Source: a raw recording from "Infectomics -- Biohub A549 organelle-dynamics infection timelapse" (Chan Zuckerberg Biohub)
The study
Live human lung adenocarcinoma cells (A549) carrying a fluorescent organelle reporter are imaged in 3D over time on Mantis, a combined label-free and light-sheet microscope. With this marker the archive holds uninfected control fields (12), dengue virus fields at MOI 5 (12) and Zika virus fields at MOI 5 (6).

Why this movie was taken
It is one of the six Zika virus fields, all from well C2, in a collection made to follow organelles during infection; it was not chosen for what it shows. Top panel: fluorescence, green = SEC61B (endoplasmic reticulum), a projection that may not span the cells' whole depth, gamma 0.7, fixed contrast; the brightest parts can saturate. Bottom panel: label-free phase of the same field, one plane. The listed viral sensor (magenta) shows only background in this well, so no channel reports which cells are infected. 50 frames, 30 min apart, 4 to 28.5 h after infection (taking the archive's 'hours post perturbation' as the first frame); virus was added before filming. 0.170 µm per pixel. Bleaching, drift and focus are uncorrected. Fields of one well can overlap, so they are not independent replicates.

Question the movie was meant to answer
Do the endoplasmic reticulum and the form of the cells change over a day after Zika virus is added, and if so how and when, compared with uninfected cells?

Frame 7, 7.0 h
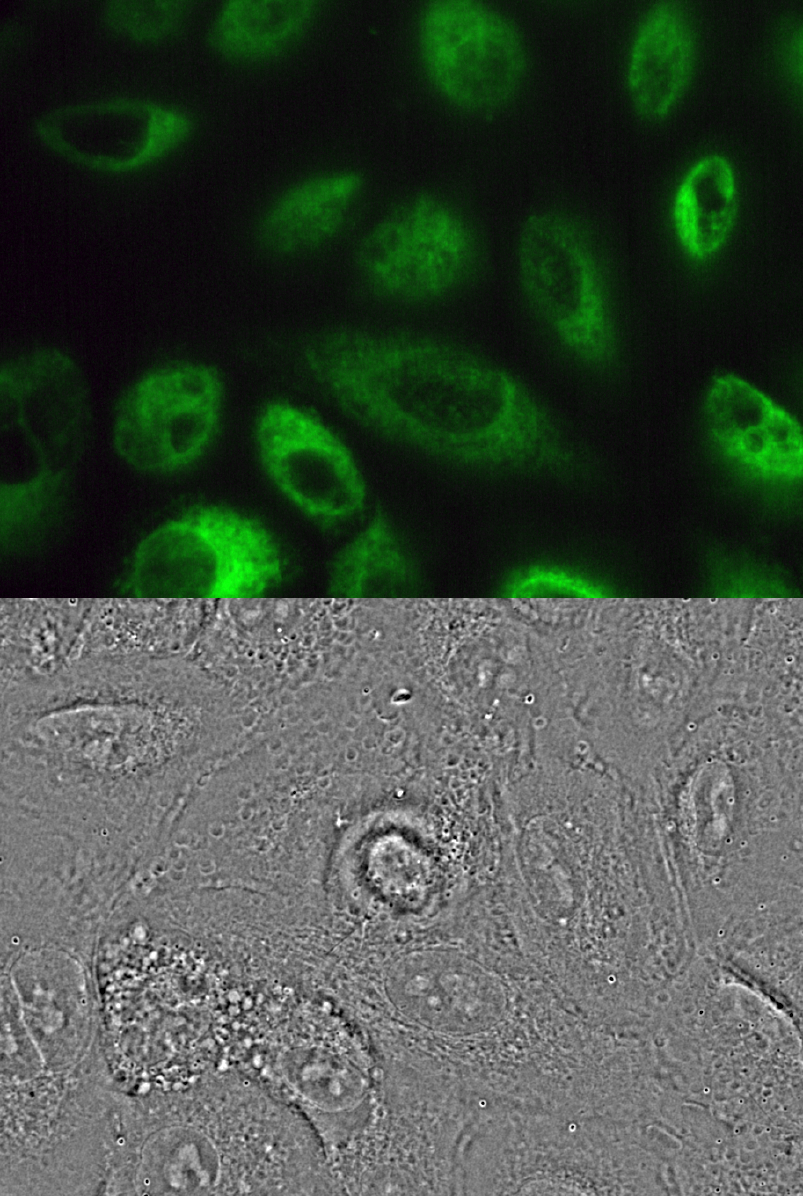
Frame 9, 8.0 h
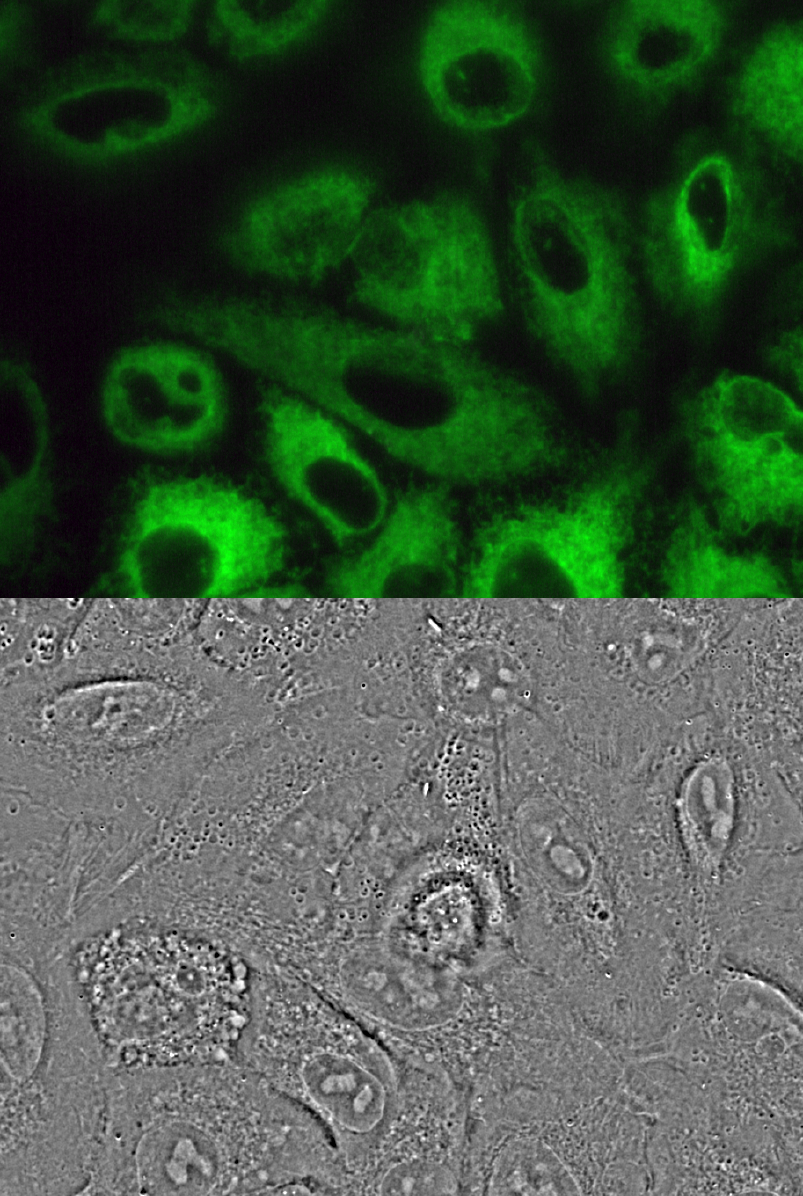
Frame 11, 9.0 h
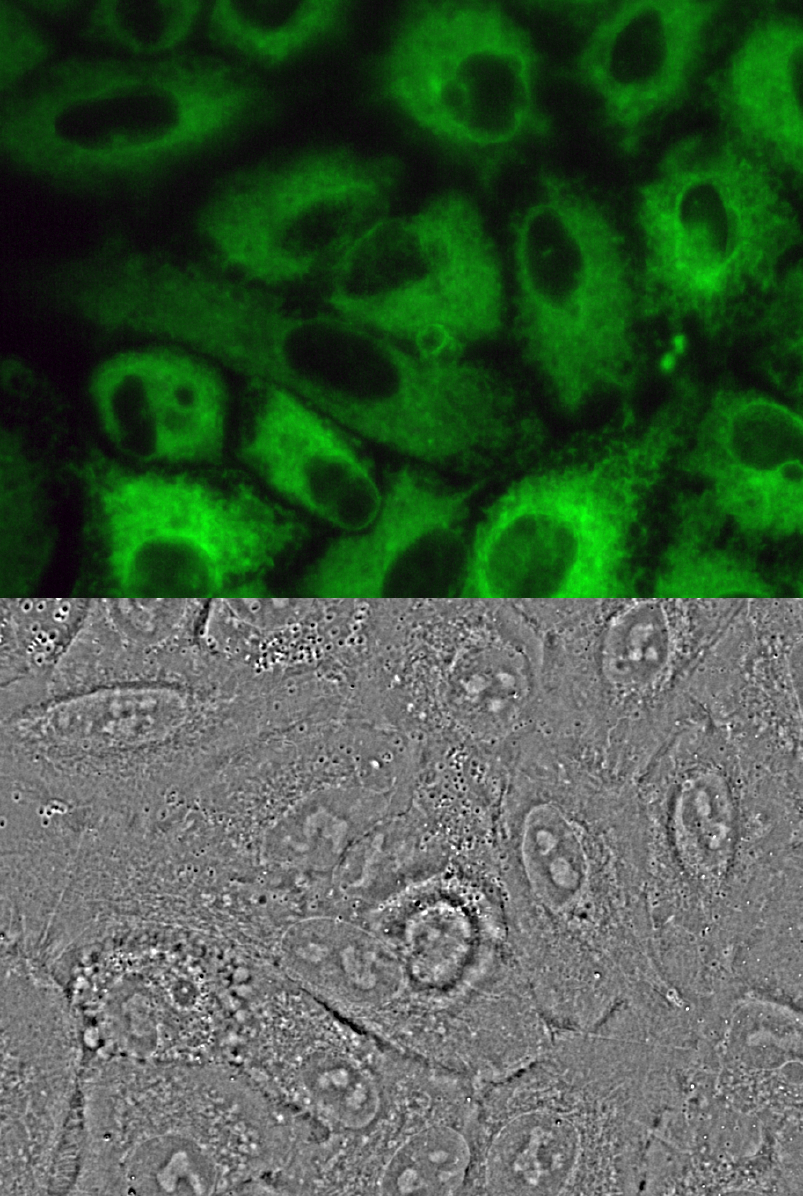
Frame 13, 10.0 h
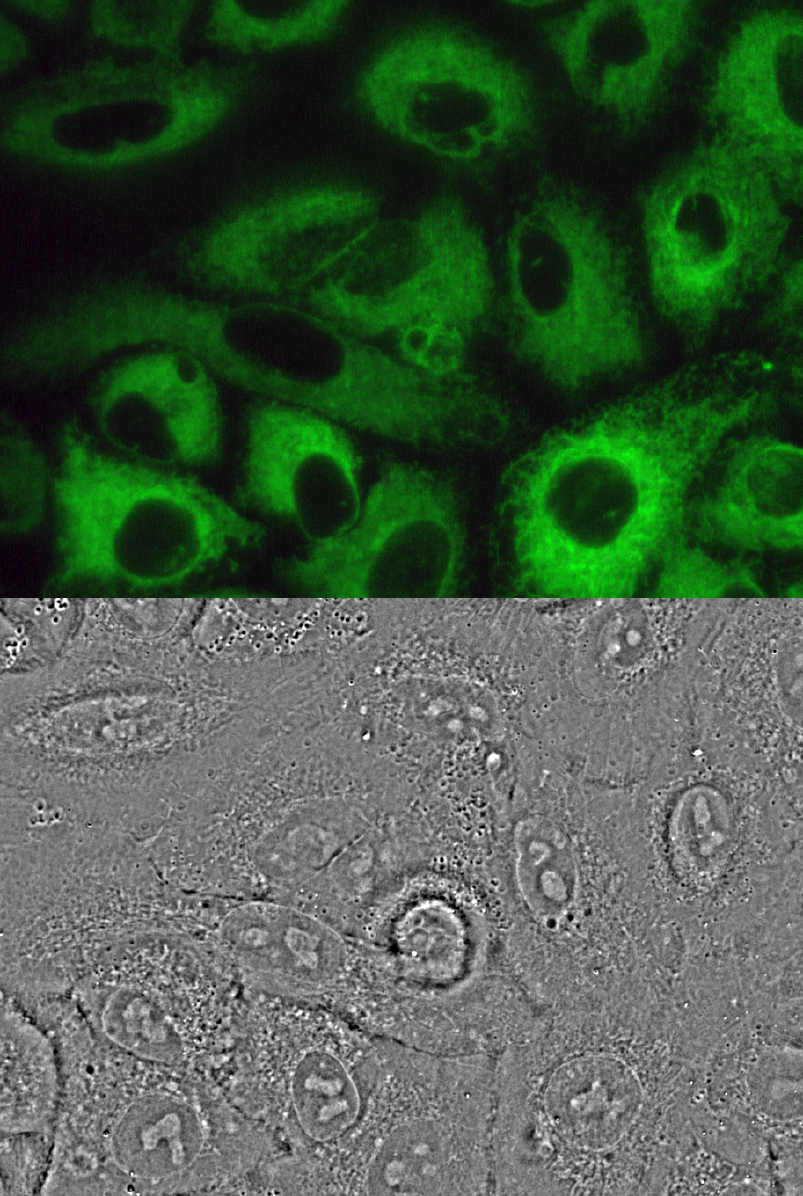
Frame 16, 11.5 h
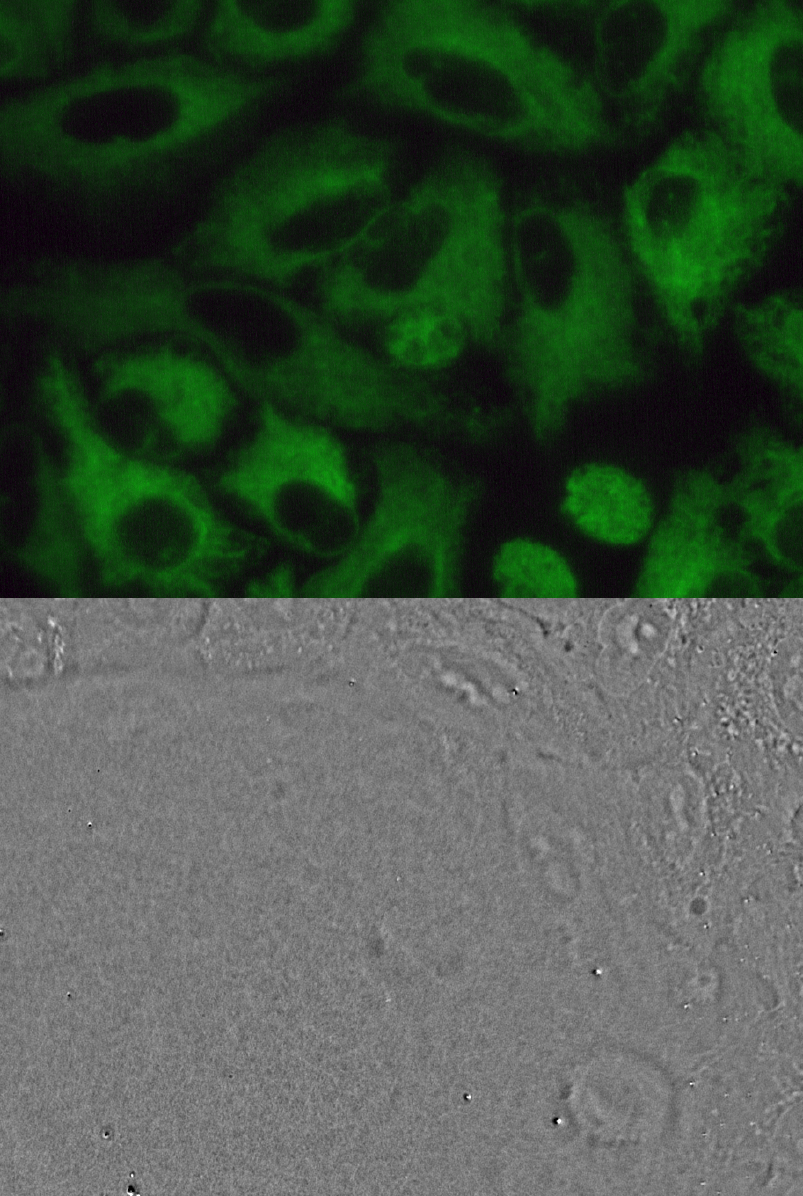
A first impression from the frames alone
The perched cell shows no clear SEC61B when the plane rises at 7 h, yet the same kind of rise shows it brightly at 16.5 h. At 7 h the plane appears to move up, but no bright ER outline matches the body. From 8.5 h a small ring appears, then two, then a filled outline by 12-12.5 h, and at 16.5-17 h it is among the sharpest ER signals in view. The cell may have sunk from well above the sampled depth, reseated after partial engulfment or detachment, or regained reporter after a near-death state. In other systems cells can recover from early apoptosis or escape from an engulfing neighbour, but neither event is shown here. Absence at 7 h is suggestive only, because the size of the focal shift is unknown.

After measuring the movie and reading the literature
A perched round cell settles onto its neighbours
In one movie, one rounded cell sitting on the cell layer shows no clear fluorescent ER at first, probably because it lies mostly above the imaged depth; over about eight hours it comes into view, flattens and survives with two nuclear profiles.

The test that would decide this, the height and total ER of the body in z-stacks, cannot be run on these projections. What follows concerns one cell in one field.

A round, refractile cell rides on the layer at 4 h, drifts over its neighbours, and by 18 h lies among them as an ER-bright cell with two nuclear profiles, kept to the end of filming. The first reader asked why its ER is not seen when the plane rises at 7 h, yet is brilliant at the rise of 16.5-17 h.

The contrast in appearance is real. No sharp ER outline fits the body in frames 1-8; granules come at 9, rings at 10-13, a filled outline by 17-18. Fine ER structure inside it is ordinary up to frame 9 (percentile 17-76) and at 99-100 from frame 18. The two rises look alike by one landmark cell, whose nuclear roof fills to 0.28 at frame 7 and 0.26 at frame 27.

Absence of reporter is not shown. At 7 h the body lies over the bright top of another cell and its footprint is filled with ER signal. A faint haze is centred on it over the dark gap in 3 of 9 early frames (1, 2, 8), but not in frames 4-6, and neighbour blur may account for it. That test is therefore weak.

Depth is the simplest account. The rings begin while the plane is coming back down, and ER cover of the field then holds at 61-69% (frames 11-15). The body's ER section is 13 µm2 at frame 10, about 96 at 23, about 190 when the plane rises at 26-27, and 79 when it falls at 31 (the largest values include ER outside the drawn disc). One measurement fits a gain of reporter as well: body brightness rises from 378 to 539 between frames 10 and 18. A projection over a limited slab could itself produce the whole seeming loss and return, by leaving out a cell that lies above it.

Recovery from apoptosis and escape from an engulfing cell are known (reviews opened). Their visible signs are missing here, but no marker tests them. Failed division before filming could explain rounding and two nuclei; its start is not recorded.

0 of 5 other movies repeat the sequence. One Zika field has a perched round cell with ER visible throughout, which never flattens. Nothing connects the event to Zika virus. The record names no paper. I read the loss and return as mainly a depth effect (about 0.8), and the resettling as a modest, unexplained single event.

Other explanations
1. Gain of reporter, including recovery from a near-death state (anastasis). For: ER brightness in the body rises after frame 10. Against: signal enters as growing sections; no blebbing of this body is seen, while dying cells here bleb strongly (main frames 42-46; dengue frames 42-50). No death marker exists, so untested. Any gain of reporter about 0.08; anastasis within that about 0.03.
2. Release from a neighbour (entosis escape). For: a bright halo surrounds the body at frames 1-9. Against: it looks like a defocus fringe, thinning as the body sharpens; no vacuole wall in ER or crescent host nucleus was seen; the body slides across cells (frames 7-9). No host label, so untested. About 0.05.
3. Focal-plane change with no movement of the cell. For: focus swings are large (frames 7, 26-27). Against: the rings arise while the plane is coming down from frame 7, which should hide a high body. Not excluded without stacks. About 0.06.
4. Two different bodies. Against: tracked at each frame, with frame 16 bridged by fluorescence. About 0.01.
Failed division or mitotic slippage would explain the rounding and is compatible with descent; its start is off film.

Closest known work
Nearest opened: PMC7563411 (entosis review; passages opened). Same: a cell may leave a neighbour alive. Differs: a crescent host nucleus and vacuole are its signs and neither is seen.
PMC6170572 (anastasis review; passages opened). Same: micronuclei and survival after a compromised state. Differs: proven apoptotic recovery, not shown here.
Search openings only, not opened: PMC7614879 (mitotic rounding and respreading; same respreading of round cells, differs in being normal division); PMC13672370 (nuclear abnormalities after mitotic slippage; same misshapen nuclei, differs in known origin); PMC9431523 (Zika cytopathic effect in A549 by impedance; same cells and virus, differs in being a population signal).
What is left as new: only one unexplained resettling of one round cell, without a mechanism.

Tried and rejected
Half-maximum area of the landmark cell failed (0 px where its nucleus is a hole); only nuclear-roof fill was kept. Phase dark-ring fitting was unstable after frame 17, so it is used only for frames 1-15. Mean ER in the body over its surround was 3.60 at frame 7 against 2.74 at frame 27, opposite to the claimed absence, but it does not separate body from underlying cell. Body ER area at frames 11-13 and 15-19 merges with neighbours (in-body fraction 0.48-0.87) and is not used for a rate. The haze test is mixed, 3 of 9 frames. The sampled look at other movies was replaced by full montages.

